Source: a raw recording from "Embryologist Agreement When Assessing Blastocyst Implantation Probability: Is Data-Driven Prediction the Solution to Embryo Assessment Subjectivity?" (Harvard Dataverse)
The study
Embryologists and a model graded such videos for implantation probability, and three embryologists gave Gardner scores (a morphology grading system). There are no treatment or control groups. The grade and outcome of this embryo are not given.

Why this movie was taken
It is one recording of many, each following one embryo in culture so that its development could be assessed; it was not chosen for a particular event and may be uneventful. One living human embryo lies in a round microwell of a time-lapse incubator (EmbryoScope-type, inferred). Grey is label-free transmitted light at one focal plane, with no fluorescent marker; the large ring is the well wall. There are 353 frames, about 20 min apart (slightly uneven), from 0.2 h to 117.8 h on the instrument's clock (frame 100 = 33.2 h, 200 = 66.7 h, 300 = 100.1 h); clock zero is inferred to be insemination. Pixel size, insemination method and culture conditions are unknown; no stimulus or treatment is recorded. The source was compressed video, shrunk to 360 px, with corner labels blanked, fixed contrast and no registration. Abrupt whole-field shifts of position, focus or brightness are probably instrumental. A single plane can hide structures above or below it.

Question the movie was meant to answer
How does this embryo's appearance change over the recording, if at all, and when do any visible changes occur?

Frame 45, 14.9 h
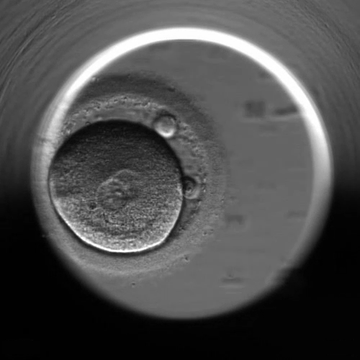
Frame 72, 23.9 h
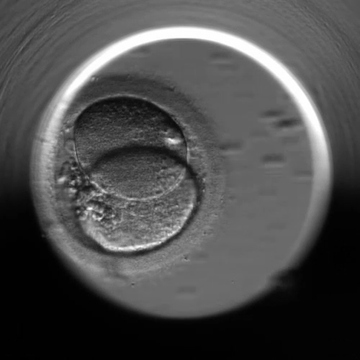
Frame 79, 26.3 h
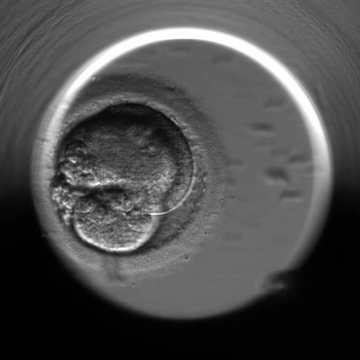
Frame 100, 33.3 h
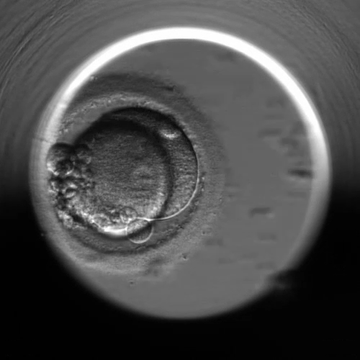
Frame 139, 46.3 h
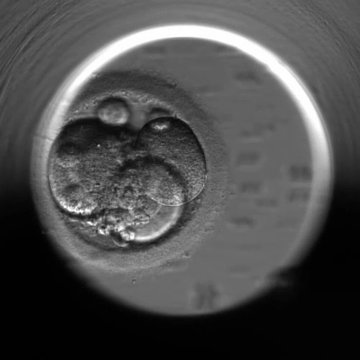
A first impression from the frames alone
A deep partial furrow forms 2-3 h after first cleavage and then relaxes. Seen: at 26.3 h a dark cleft cuts about halfway into one blastomere and isolates a rounded lobe. By 26.9 h the cleft is nearly gone, and later this is one smooth cell with a nuclear ring. Known: a new mitosis this soon would be unusual, and reverse cleavage occurs in human embryos. Inference: the cortex that sheds fragments may also make an ectopic contractile ring, so fragmentation and pseudo-furrowing could share one actomyosin fault. A multipolar division whose third furrow failed would instead leave a cell with extra chromosomes.

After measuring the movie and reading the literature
A fresh embryo cell briefly pinches, then rounds
In one two-cell human embryo, the cell beside shed fragments was notched deeply from one side for about an hour, two to three hours after the first division, then smoothed out and later divided in two; one of three other embryos viewed showed a comparable bulge that came and went.

What cannot be tested comes first: there is one focal plane and no marker, so neither the force behind this cleft nor the full number of nuclei can be known. The counts are one cell in this embryo, and a similar lobe in one of three other movies.

The first reader saw a real event. The embryo divides between frames 69 and 70, about 23.3 h, and fragments soon crowd the left end of the division plane. Two hours later a dark notch opens in the lower cell beneath them. By eye it reaches about half to 60% across by frames 78-79, sets off a rounded lobe, is gone as a cleft by frame 81, and leaves a smooth outline by frames 83-84. An edge measure rises to 124-157 at frames 77-79, against 9-18 in the zygote. The same measure reaches 68 on ordinary two-cell edges and stays at 22-59 afterwards, because a granular seam persists. Well position, brightness and focus are steady.

The lobe is unlikely to be a new division. The outline is continuous at frames 76-77, one nuclear ring is seen later, and the cell divides in two at about 36.0 h, its sister at 39.3 h. This also argues against a failed three-way division, though no clear nucleus was seen in the sister, so the plane does miss nuclei. Overlap is less likely because bright-over-dark fits two facing convex edges, but a single plane could still flatten a fold.

The cleft falls within a burst of shape change: image-to-image difference roughly doubles at frames 70-81 and settles by frame 85. The simplest account, which is inference, is that the newly divided cell folds in from its fragmenting side and then rounds up. The cell is also sliding over its sister, and fragments fill the cleft, so passive bending is a serious rival. A complete contractile ring is not shown, and a shared actomyosin fault is untested.

In QQBV_283, also fragmenting, a larger lobe is set off about three hours after cleavage, shrinks and disappears by 32.3 h, leaving two cells. TGNE_195 is too fragmented to judge; RLOF_915, with few fragments, shows none. Four embryos cannot establish a link with fragmentation.

The record says nothing about it, and the paper was not found. The nearest review opened, PMC8836137, already ties fragmentation to abnormal cytokinesis and the cortex and reports reabsorbed fragments; reverse cleavage and ruffling are named categories. What remains is one timed case of a known kind, which a scorer might mistake for a third cell.

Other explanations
1. Purely passive fold: the cell bends round its neighbour and fragments wedge into it (about 20%). For: sliding at frames 75-83, fragments in the mouth. Against: the tip at frames 78-79 extends past most fragments; the QQBV_283 lobe is hard to explain by wedging. Test needed: myosin imaging; cannot be run.
2. Complete ectopic contractile ring, the first reader's form (about 10%). For: deep, straight cleft. Against: one-sided, right edge barely waisted by eye.
3. Failed third furrow, or reverse cleavage of a third cell (about 5%). Against: two smooth-outlined cells at frames 70-71 and no third cell before frame 76, one nuclear ring seen, two-way divisions at frames 108 and 118. Weakness: no clear nucleus was seen in the sister cell either, so this plane does miss nuclei, and a second one cannot be excluded. Nuclear counts in other planes cannot be made.
4. Overlying fragments or cell overlap giving a false cleft (about 5%). Against: edge polarity fits a gap, and the line advances then withdraws over several frames. Other planes would decide and are not available.

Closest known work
Nearest opened: PMC8836137 (passages read), a review citing loss of spindle-cortex interplay with blebs and fragments, cytokinesis inhibitors blocking fragmentation, and fragments reabsorbed. Same: reversible fragmentation tied to cytokinesis and cortex. Left as new: the timed course of a partial cleft in one two-cell blastomere, with its later division; no such case in the passages read.
PMC11092204 (passages read): systematic review; fragments can be expelled or reintroduced; abnormal cytokinesis among causes. No furrow timing in passages read.
PMC9356443 (passages read): reverse cleavage as fusion and failed cytokinesis. Differs: this cleft never completed.
PMC10036495 (passages read): bovine; ruffling before first division, reverse cleavage after complete division. Differs in timing and completeness.
PMC13218983 (passages read): human classes including rapid cleavage (two-cell stage no longer than 5 h) and reverse cleavage. A transient lobe could be misread as rapid cleavage; that is inference.
PMC5484709 (not opened, abstract opening only): failed cytokinesis in haploid parthenotes.
Recalled, unchecked: papers on abnormal first cytokinesis with pseudo-furrows and on mouse fragmentation from ectopic polar-body-type contractility.

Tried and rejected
Drift, brightness, focus jump, repeated frames: none at frames 76-82. Compression, shrinking and fixed contrast are unlikely to make a 50 px line that advances and withdraws over five frames, but a single plane could flatten a fold or overlap into a cleft. Hessian detector failed on a library argument, replaced by the edge score. Automatic lobe width in QQBV_283 failed on texture. Run length not used as depth. Searches gave no title or abstract opening describing this event; that is not proof of absence.

